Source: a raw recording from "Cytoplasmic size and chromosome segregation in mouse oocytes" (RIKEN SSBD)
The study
The authors artificially decrease or enlarge the cytoplasm of mouse oocytes, film controls alongside, and ask whether cytoplasmic size affects the acentrosomal spindle, the chromosomes and the timing of anaphase in meiosis I.

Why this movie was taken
It is one of many live recordings made to compare oocytes of different cytoplasmic size. Whether this one is halved, doubled or a control was not recorded, and the stage at the first frame is not recorded. Confocal. Left: fluorescence, maximum projection of 11 planes 4 µm apart, so depth is lost. Green (EGFP channel) is probably spindle microtubules and magenta (mCherry channel) probably chromosomes; both are inferred, as the archive names no markers. Right: transmitted light, middle plane only. 0.119 µm per pixel, field 53 µm. 200 frames, about 4.87 min apart, 0 to 968.7 min; 24 are missing and appear black. Jumps of the whole field are probably the microscope re-centring. Smoothed, gamma 0.8, fixed contrast per channel for this movie alone; bleaching uncorrected. Nobody chose it for what it shows, so it may be uneventful.

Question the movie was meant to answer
How do the green and magenta signals and the cell's appearance change over the recording, if at all, and when?

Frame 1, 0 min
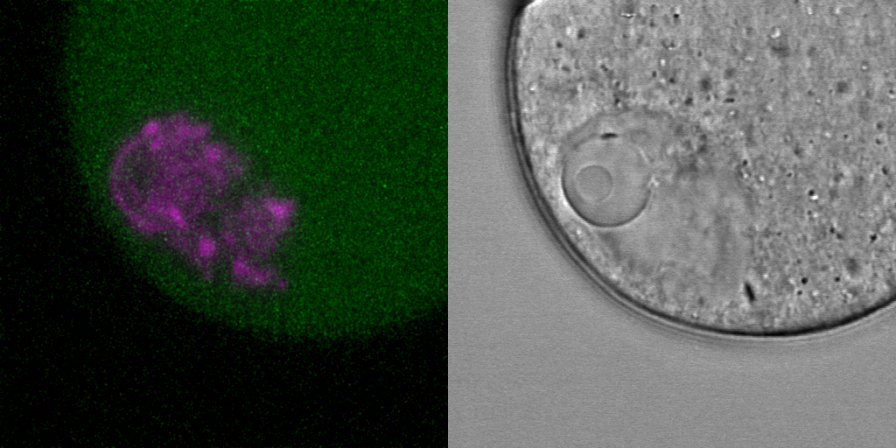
This is a mouse oocyte in meiosis I, an outsized cell that must divide very unequally, keeping nearly all its cytoplasm and expelling a small polar body. The oocyte waits in prophase with its paired chromosomes inside a large nucleus, the germinal vesicle. In mouse oocytes, Cdk1 activation then breaks the envelope down, and microtubules nucleate from many organising centres, without centrioles, and are sorted into a bipolar spindle that aligns the bivalents. Anaphase waits for the spindle checkpoint to be satisfied and APC/C to be activated. The study asks whether cytoplasmic volume, which sets how diluted or plentiful spindle and checkpoint components are, alters these steps.

Here the oocyte is still in late prophase or just at germinal vesicle breakdown. The nucleolus persists as a smooth sphere about 10 µm wide, with a vacuole inside, and probable chromatin wraps it in a partial shell while bright clumps spread through the adjacent granule-free nucleoplasm. The probable microtubule reporter fills the cytoplasm evenly but is roughly a quarter dimmer over this nuclear area, so the nucleus probably still keeps much of it out. No sharp envelope is visible in this single plane, so breakdown may be starting. No focus of reporter marks a spindle yet. The nucleus lies close to the cortex. With the cell only partly in view, I can't assign its size class.

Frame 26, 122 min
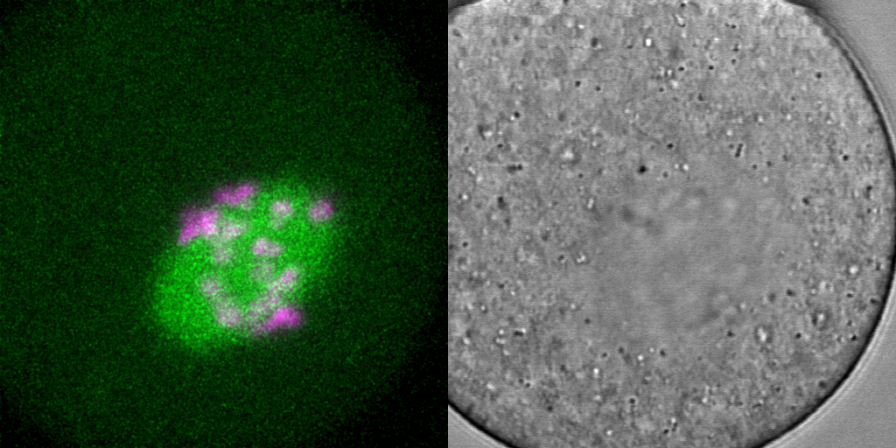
The oocyte has gone through nuclear breakdown and is in prometaphase, turning a mass of microtubules into a bipolar spindle. A small patch of the probable microtubule reporter appears beside the chromatin by 5 min and sits among it by 15–20 min, while the nucleolus is still intact. Between 24 and 29 min the nucleolus vanishes, the chromatin shell around it collapses into bright compact chromosomes, and the reporter's dim zone over the nucleus fills in, so breakdown is complete by then. At 29–34 min the cortex over the former nucleus bulges outward, and the cell is round again by about 54–58 min; no zona pellucida is visible to restrain it, but nothing here shows whether cortical contraction or outside contact causes the bulge.

Microtubules then envelop the clustered chromosomes, which by 82 min have spread as separate bodies around a microtubule ball. The ball grows and, from about 107 min, lengthens to about 25 µm, with chromosome-poor lobes at opposite ends and chromosomes in a broad belt between them, not yet a plate. Chromosome-driven nucleation and organising centres probably built the ball, and in mouse oocytes kinesin-5 slides such a mass into two poles (PMC12457643). The mass has also moved inward, from about 11 µm beneath the cortex at 29–34 min to about 20 µm. The visible outline fits a circle about 61–63 µm across, below the usual 70–80 µm, so a halved oocyte is plausible, unless this plane misses the equator.

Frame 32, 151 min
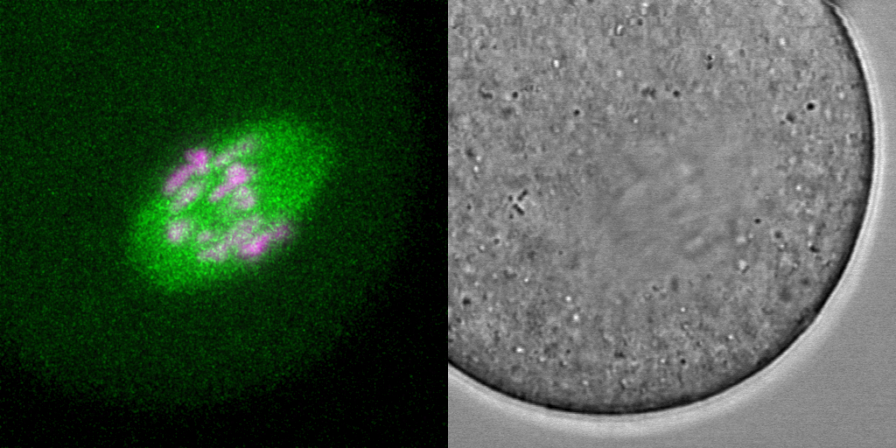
The spindle is now plainly bipolar, and its microtubules are beginning to orient and probably stretch the bivalents along its axis. Over these 29 minutes the microtubule mass grows from about 25 to 28 µm long and narrows slightly, becoming a broad ellipse, as expected if antiparallel sliding by kinesin-5 is still driving its poles apart. A lone chromosome that lay toward one pole merges visually with the others by 136 min, leaving that end largely clear.

Several chromosomes change from rounded clumps to rods parallel to the long axis, most clearly at 141–146 min, when slender ones lie along the spindle's surface. Streaks in the granule-free zone run the same way. This fits homologous kinetochores being pulled toward opposite poles, although lateral sliding along microtubules could also align them. The belt remains wide and uneven, so this is still prometaphase; in other mouse oocytes, stable end-on attachment takes hours.

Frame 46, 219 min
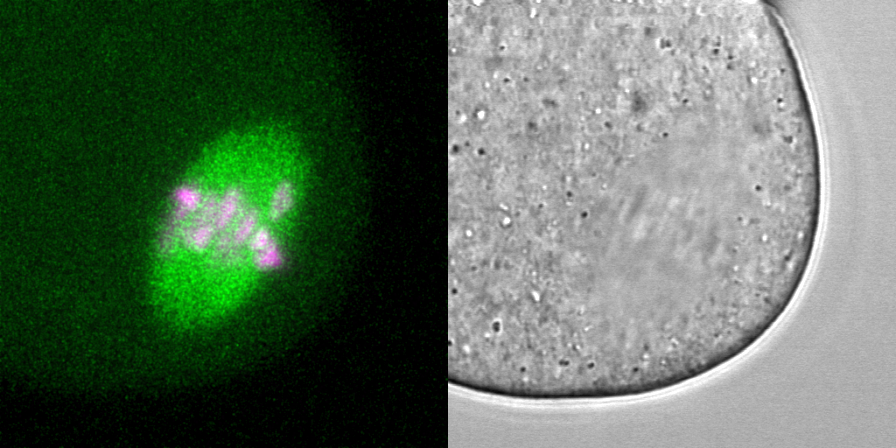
The oocyte is gathering its bivalents toward the spindle equator, but congression is unfinished. The chromosome belt tightens from about 13 to 9–10 µm along the spindle, and most chromosomes are now side-by-side rods along its axis, as expected if homologous kinetochores are pulled poleward in opposite directions. One chromosome, distinct by 209 min, still sits toward the pole nearer the side cortex, and others overhang the spindle edge, so this is late prometaphase. In other mouse oocytes, chromokinesins and kinetochore motors center bivalents while attachments are corrected.

Spindle length stays near its peak of 27–28 µm, so pole separation has probably come close to balance. The spindle turns about 15° one way by 175–180 min, then nearly 40° back by 219 min. Its bearing from the cell centre swings the same way both times, though by less in the second, which favours whole-cell rolling as a main cause. Its centre also comes closer to the cortex, from about 19 to 15 µm, which actin-driven migration could explain. Over the same period the nearby cortex flattens on one side and curves more tightly below, perhaps from altered cortical tension or outside contact.

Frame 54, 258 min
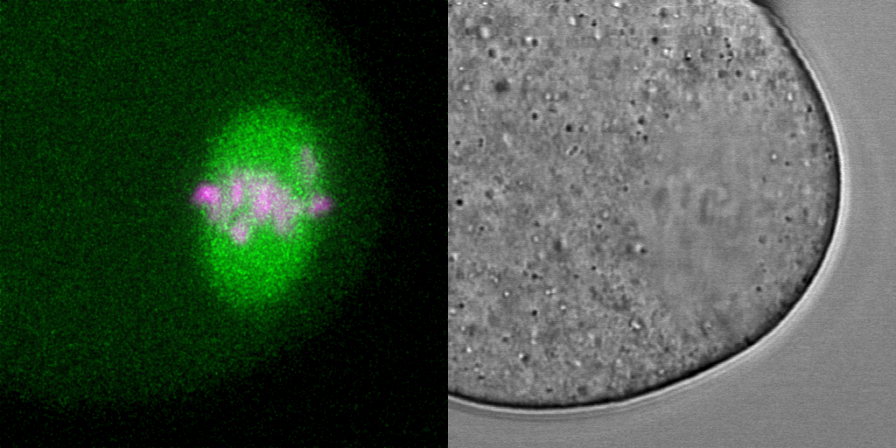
The oocyte remains in late prometaphase, holding back homolog separation while bivalents are still being positioned. The chromosome belt stays about 9 µm deep along the spindle. The outlying bivalent on the cortical side overlaps the belt at 234–239 min, but is distinct again by 243 min and lies about 5 µm poleward of the equator at 258 min. It may be shuttling as its attachments turn over, though spindle rotation could superimpose it in projection. Two rounder chromosomes persist just beyond opposite edges of the microtubule mass, perhaps held on its surface. Unaligned bivalents fit an APC/C that is still restrained, although the mouse oocyte checkpoint can tolerate some misalignment.

The spindle turns about 25°, mostly at 224–234 min, ending nearly parallel to the nearest cortex. Its projected length falls from about 28 to 25 µm, which could mean tilting rather than shortening. Its distance from that cortex changes little, so migration isn't established. The overlying cortex becomes more tapered, perhaps through altered tension or cell rolling.

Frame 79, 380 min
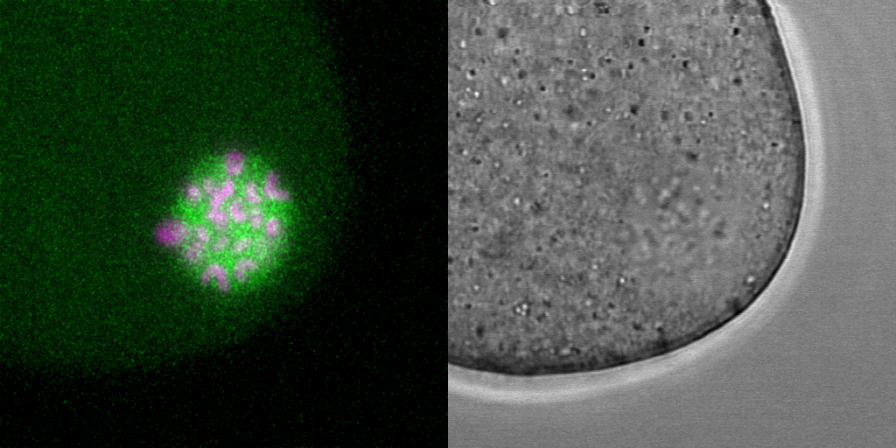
The spindle has tipped until one pole points almost along our line of sight, so we now look onto the chromosome plate. Its projected length falls from about 25 to 21–22 µm by 331–355 min, when it also swings about 40° in plane by 345 min and back, and then to a near-circle 14–17 µm across, close to the former spindle width. At 306–345 min one bivalent stands out as a rod about 8–9 µm long along the axis, as expected under strong opposed tension. By 380 min chromosomal rods have shortened to dots and arcs spread over the disc, and similar spots occupy the transmitted-light middle plane. Tilt explains the disc better than collapse does. Part of the earlier loss of length may be real, however, because the spindle also narrows slightly, from about 15 to 14 µm, which tilting an elongated body would not do.

About 18–20 bodies are distinguishable, near the 20 bivalents expected in mouse, with no sign of homolog separation. APC/C is therefore probably still restrained, but the plate's tightness can't be judged from this angle; one peripheral body still protrudes.

The spindle centre has come about 3 µm closer to the visible cortex, now about 11–12 µm away. Actin-driven migration could contribute, but the cortex also changes from tapered to blunt, so the whole oocyte may be rolling.

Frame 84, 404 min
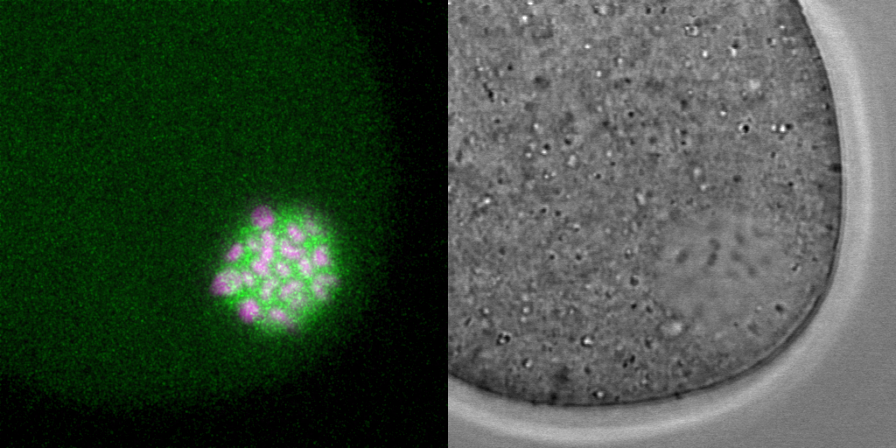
The oocyte remains before anaphase, its spindle rocking rather than dividing. From near end-on at 380 min, the spindle tips partly sideways, so that by 394 min it projects as an ellipse about 18–19 µm long, with chromosome-poor microtubule lobes on either side of the bivalents. By 404 min it is a 15 µm disc again. Building and dismantling lobes this quickly is less likely than tilting, which strengthens the earlier reading that the spindle turned rather than collapsed.

The bivalents stay spread as dots and short rods, with no second set emerging, so APC/C is probably still restrained. The body that protruded most at 380 min falls within or against the edge by 385 min, perhaps through rotation. Another holds its place at the rim, and others appear there by 404 min.

The spindle stays 12–13 µm from the cortex, which becomes rounder. Net migration is not evident; cytoplasmic flow or whole-oocyte rolling could cause the rocking.

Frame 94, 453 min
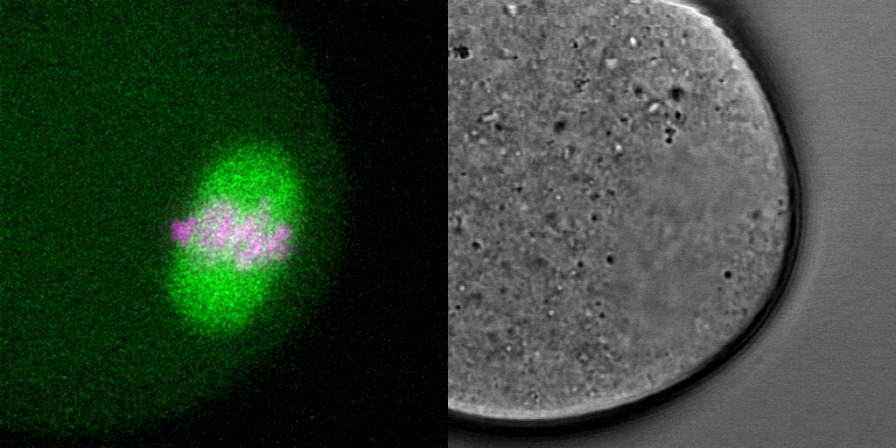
The oocyte is approaching a metaphase arrangement, with its bivalents gathered in one equatorial belt and no homolog separation visible. The spindle turns from near end-on back to side-on: its projected length rises from 15 to about 18 µm by 419 min and 23–24 µm by 453 min, and the spread of dots becomes a band with microtubule lobes on both sides. The return of a full bipolar spindle argues strongly that the earlier disc was tilt, not collapse.

At 443 min, rod-shaped bivalents lie side by side along the axis, as expected under opposed kinetochore tension. By 453 min the belt is about 7–8 µm deep, compared with 9 µm at 258 min, so alignment has probably improved, though residual tilt blurs this. The persistent rim chromosome proves to be near the equator but outside the microtubule mass, on the side away from the cortex. APC/C is probably still restrained.

The spindle lies roughly parallel to the nearest cortex, still about 12 µm away, so rotation has brought no clear migration.

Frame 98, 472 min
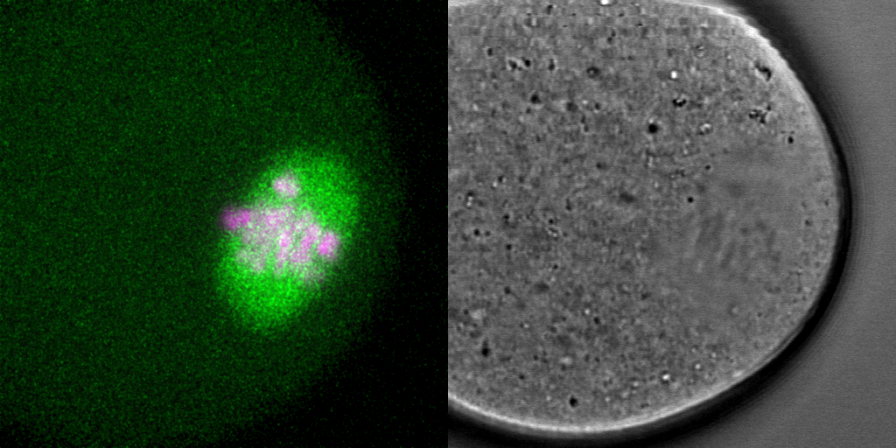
The oocyte is still in late prometaphase, with homologs unseparated and at least one bivalent apparently off the equator. By 462 min a compact body sits at the edge of the belt, and by 472 min a gap separates it, leaving it about 6 µm poleward. It could have lost a stable attachment and been carried poleward. However, the belt also broadens toward both poles to about 9–10 µm, while the spindle's projected length dips slightly from 23–24 to 22–23 µm. Renewed tilt would do this by projecting the plate's upper and lower margins to opposite sides, so part of the displacement is probably geometric. My 453 min suggestion of improved alignment was therefore too confident.

The other bivalents remain rods parallel to the spindle axis, also visible in transmitted light, and no two chromosome sets separate, so APC/C is probably still restrained. The rim chromosome remains outside the microtubule mass. The spindle stays about 12 µm from the cortex, again without clear migration.

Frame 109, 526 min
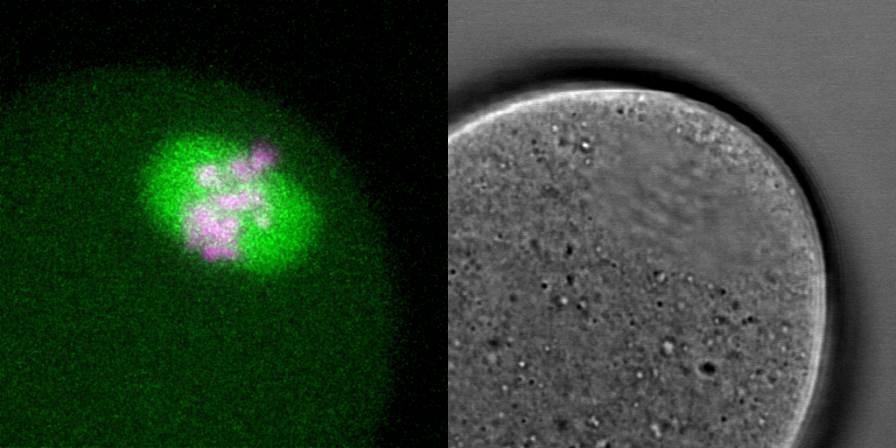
The oocyte is still held before anaphase. Its spindle tips almost end-on at 482 and 506 min (a disc about 16 µm across) and back toward side-on at 492 min (about 24 µm long) and 516–526 min (about 21–22 µm). At 506 min roughly 20 bodies are spread across the disc, matching the mouse's 20 bivalents, with no sign of paired sets separating. APC/C is therefore probably still restrained.

At 492 min the belt is again about 7–8 µm deep with no isolated poleward body, so the displacement at 472 min was probably mostly tilt. Bodies lying about 4 µm off the equator toward each pole at 526 min may be tilted too, so alignment remains uncertain.

Between 492 and 526 min the spindle axis turns nearly 90° in plane, and the direction to its nearest cortex turns similarly. It stays about parallel to that cortex and 11–12 µm away, which favours whole-oocyte rolling over migration. A rim chromosome now faces the cortex, so the spindle may also have turned about its own axis, or this is another bivalent.

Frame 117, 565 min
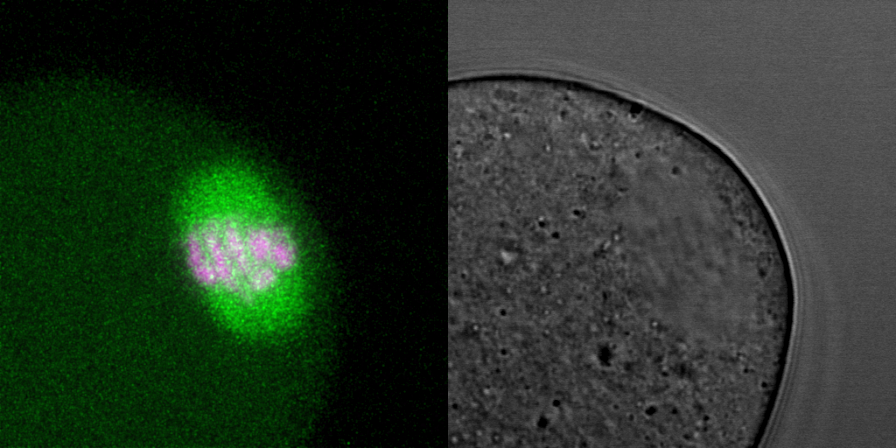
The oocyte still holds its homologs together, but its bivalents are now gathered in a clearer equatorial belt, suggesting late prometaphase close to metaphase. The spindle stays largely side-on, projecting 22–25 µm long from 540 min onward. By 560–565 min most bivalents are rods lying side by side along its axis, as expected when sister-kinetochore pairs are pulled toward opposite poles. The body protruding toward the cortex rejoins the belt by 531–540 min, so it was not lastingly detached. Another at the opposite rim, distinct at 560 min, merges by 565 min, through movement or projection. One bivalent still lies on the belt's poleward edge, and the belt remains 8–9 µm deep, so full alignment isn't established.

With no two sets separating about 9 h after the nucleolus was lost, APC/C is probably still restrained. That is already late for this dataset: in three sister recordings homologs separated roughly 6, 8 and 9 h after nucleolus loss.

The spindle axis and its bearing from the cell centre turn together, by some 25–40°, again favouring rolling. The spindle centre is now only about 10 µm beneath a sharply focused cortex, compared with 12–13 µm at 526 min and about 20 µm at 122–150 min. That cumulative approach makes partial migration plausible, but the spindle still lies broadside rather than with one pole leading.

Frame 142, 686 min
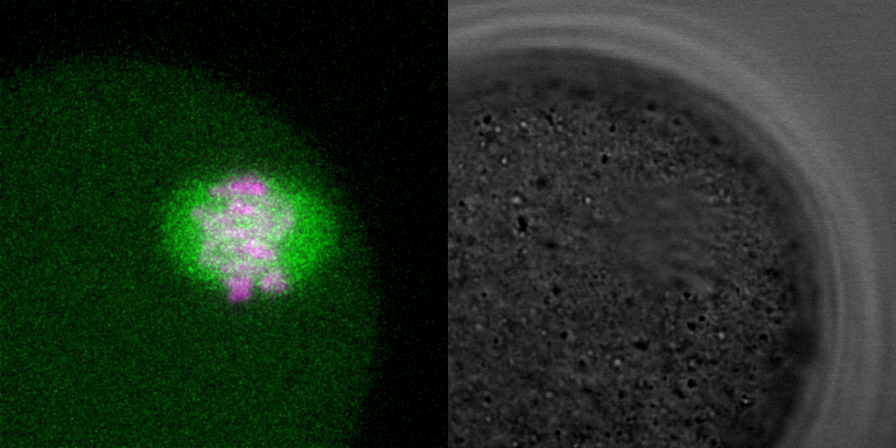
The oocyte still has its homologs joined, and a recurring turn of the spindle accounts for most of what changes. Side-on at 604 min, the bivalents form a belt about 8 µm deep with chromosomes overhanging the microtubules at both ends. At 623 min they are parallel rods, consistent with opposed kinetochore tension. By 637–642 min the spindle is nearly end-on, a 13–15 µm disc showing about 20 bodies, so homologs had not separated. By 686 min it has tipped partly back, about 20–21 µm long. Its belt now spans about 10–12 µm, probably because of residual tilt; with no gap between two sets, anaphase is not supported.

At least one chromosome lies at the rim or outside the microtubule mass from 637 to 686 min, so some bivalents may be held at the spindle surface. APC/C is probably still restrained, about 11 h after nucleolus loss.

The spindle centre stays 9–10 µm from the cortex until about 642 min, then projects 12–14 µm away. The spindle axis now appears oblique to the nearest visible cortex, which in-plane rolling alone would not produce. The transmitted-light edge loses focus from about 657 min, as expected if the oocyte is also rolling out of plane, and this makes further migration hard to judge.

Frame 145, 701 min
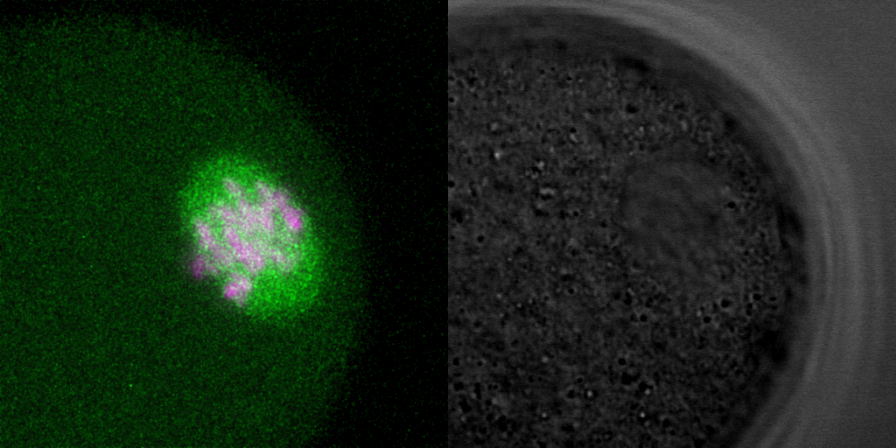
The oocyte keeps its homologs joined while the whole spindle pivots with its bivalents. Its axis swings about 45° in 15 minutes, fairly steadily, and the two bodies at the rim and the cluster at the opposite edge travel around with it, so microtubules and chromosomes turn as one unit. The nearby cortex barely changes direction, and the spindle stays about 12 µm from it, ending roughly parallel to it again. That strengthens the 686 min suspicion that in-plane rolling alone is not responsible. Cytoplasmic flow or actin forces on the spindle could turn it, and out-of-plane rolling could contribute.

By 701 min many bivalents are rods parallel to the axis, consistent with opposed kinetochore tension. They spread over about 12–13 µm without forming two sets, while the spindle projects about 21–22 µm long. Tilt probably explains this spread, though imperfect alignment may add to it. The two rim bodies, one outside the microtubule mass, are now more distinct. APC/C is probably still restrained.

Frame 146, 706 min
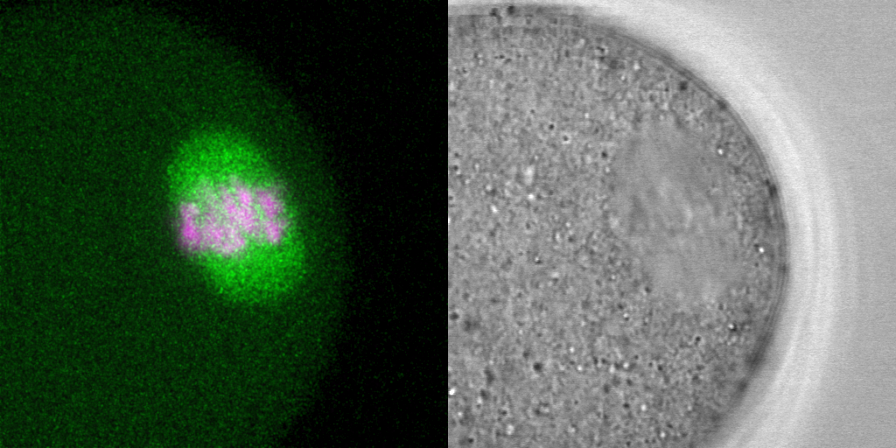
The oocyte's spindle has tipped back toward side-on, and its bivalents again form a compact equatorial belt with homologs still together. In about 5 minutes the belt's depth along the axis shrinks from 11–13 to 8–9 µm, while the projected spindle lengthens by about 1 µm, to 22–23 µm, and clear microtubule lobes reappear at both poles. Such rapid congression of nearly every bivalent is less likely, so tilt probably caused most of the earlier spread.

The two distinct rim bodies are no longer separate from the belt, although bright chromosomes remain at both lateral edges; the rim bodies may have moved inward or simply overlap the others now. Rods along the axis fit continuing opposed kinetochore tension, and without two separating sets, APC/C is probably still restrained.

The spindle lies roughly parallel to the cortex, about 12 µm away, so further migration is not evident. The transmitted-light edge is still blurred, but the diffuse reporter's outline fits a circle about 61–62 µm across, matching the early estimate.

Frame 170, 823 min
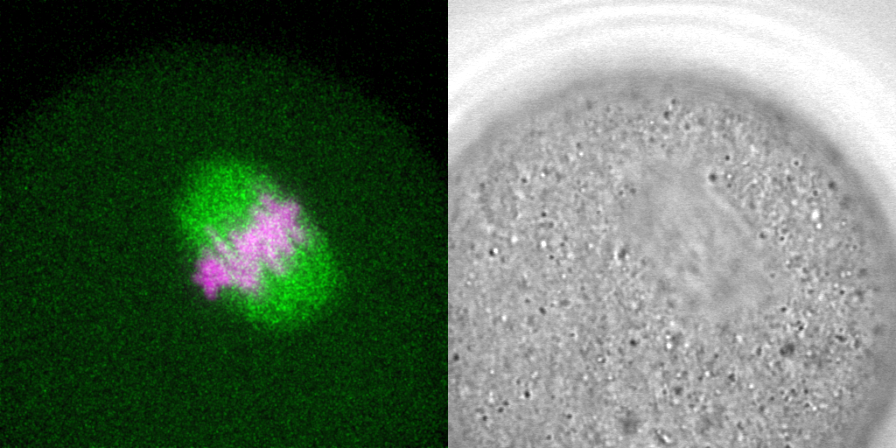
The oocyte is still holding its homologs together while its spindle keeps tipping. It is nearly end-on at 720 min, projecting about 18 µm long, and partly so at 739–759 and 788 min (19–20 µm), when the bivalents look like dots and short rods scattered over a disc. It is side-on, about 22–23 µm long, around 769–778 min and again from 793 min. The chromosome spread follows this tipping: about 12 µm in the tilted views, 9–10 µm at 769–778 min and 7–8 µm by 823 min, many of them rods parallel to the axis. Tilt therefore explains most of the change, though some real congression remains possible.

One bright body persists at the spindle's rim on the side away from the cortex from 725 min onward, so at 706 min it had more likely been hidden by overlap than drawn in. It lies near the equator but largely outside the microtubules, and its attachment state is unknown.

APC/C is probably still restrained about 13 h after nucleolus loss, well past the 6–9 h at which three sister recordings separated their homologs. The checkpoint, cell condition or imaging stress could contribute. From 735 to 823 min the spindle's projected position moves from about 20 to 9 µm off the cell centre while the cell edge goes further out of focus. Out-of-plane rolling that carries an eccentric spindle over would do this, so the projected separation from the cortex, now about 19–21 µm, no longer measures migration.

